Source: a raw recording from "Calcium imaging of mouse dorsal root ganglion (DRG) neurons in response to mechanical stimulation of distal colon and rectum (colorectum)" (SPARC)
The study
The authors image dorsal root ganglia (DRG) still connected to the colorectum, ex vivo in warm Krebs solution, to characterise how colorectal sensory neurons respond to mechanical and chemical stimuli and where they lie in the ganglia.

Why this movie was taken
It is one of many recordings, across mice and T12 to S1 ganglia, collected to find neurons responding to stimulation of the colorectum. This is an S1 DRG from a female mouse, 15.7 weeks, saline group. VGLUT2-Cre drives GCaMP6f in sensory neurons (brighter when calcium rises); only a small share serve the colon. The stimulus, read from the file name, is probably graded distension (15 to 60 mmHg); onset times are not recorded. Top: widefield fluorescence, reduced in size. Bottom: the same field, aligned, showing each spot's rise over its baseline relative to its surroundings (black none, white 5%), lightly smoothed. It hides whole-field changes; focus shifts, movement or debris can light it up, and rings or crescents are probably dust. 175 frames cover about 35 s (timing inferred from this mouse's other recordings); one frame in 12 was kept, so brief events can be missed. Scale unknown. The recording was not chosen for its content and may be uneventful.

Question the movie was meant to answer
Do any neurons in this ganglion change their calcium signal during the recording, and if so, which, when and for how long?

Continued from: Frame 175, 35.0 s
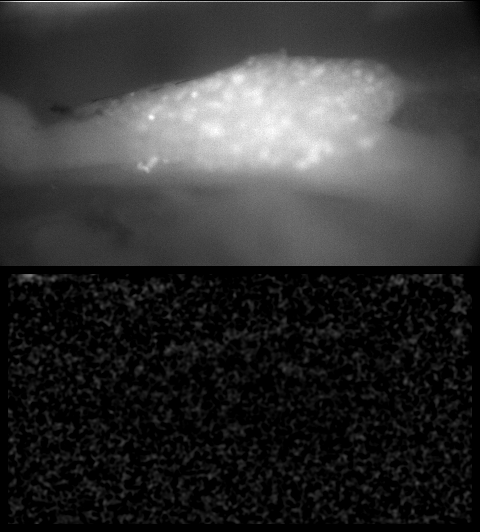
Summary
This S1 ganglion holds VGLUT2-lineage sensory neurons, a few of which serve the colorectum. In such afferents, stretching the gut wall is known to trigger spikes that can invade the soma, open voltage-gated calcium channels and brighten GCaMP6f. Here the ganglion was displaced four times, at about 6.6 to 11.5, 13.2 to 18.0, 19.6 to 24.4 and 26.1 to 31.1 s, the first least and the fourth most. Each lasted about 5 s, like the 15, 30, 45 and 60 mmHg steps used in this kind of preparation (PMC6513768), so the movement probably marks the distension.

Two small neurons fired within these periods and fell quiet between them, while the other somata stayed within the noise. The neuron in the tapering half burst late in the first step, repeatedly in the second, most strongly in the third (about 3% above its surroundings at 24 s) and only weakly in the fourth. The blunt-end neuron joined from the second step and was strongest in the fourth. Both changed brightness while the tissue was held still, so displacement alone does not explain them. The arcs that appear with displacement, clearest from 26.4 to 31.0 s, are dust on the optics.

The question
Yes, two neurons change their calcium signal. The tapering-half soma is active at about 10 to 11.9, 13.3 to 18.5, 19.7 to 20.7, 21.3 to 25.5, 26.4 to 27.2 and, weakly, 29 to 31 s. I am confident that it fired. The blunt-end soma is active at about 15.3 to 16.1, 21.1, 22.3 to 24.1 and 26.4 to 31.4 s, peaking at 28.2 and 30.4 to 30.8 s. It is probable but less secure, being at the tissue edge. The link to distension is an inference from the movement. Small edge features at 1.4 s and after 30 s are probably shifts, and firing that was brief or deep could have been missed.

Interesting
1. The two cells suggest different thresholds. Low-threshold afferents respond at all four pressures and high-threshold ones only from 30 mmHg (PMC6513768); the tapering-half neuron resembles the first and the blunt-end neuron the second. My confidence is moderate for the first and low to moderate for the second. Pressure recorded with the images, and repeated steps in mixed order, would test it.

2. The tapering-half neuron weakened at the largest step. A second recording from this ganglion, probably of the same protocol in another focal plane, shows the same order at the same soma, so chance is unlikely. It may have adapted, failed to carry spikes into the soma, or moved out of focus. Starting with the highest pressure would separate adaptation from the others, and imaging several depths would test focus.

3. The same soma also brightened during luminal flow in two other recordings from this ganglion, with a single displacement of about 22 s. Afferents answering both flow and distension were not found in S1 before (PMC6513768). It could be such a cell, or a stretch-sensitive one driven because flow distends the gut. Measuring pressure during flow would help decide.

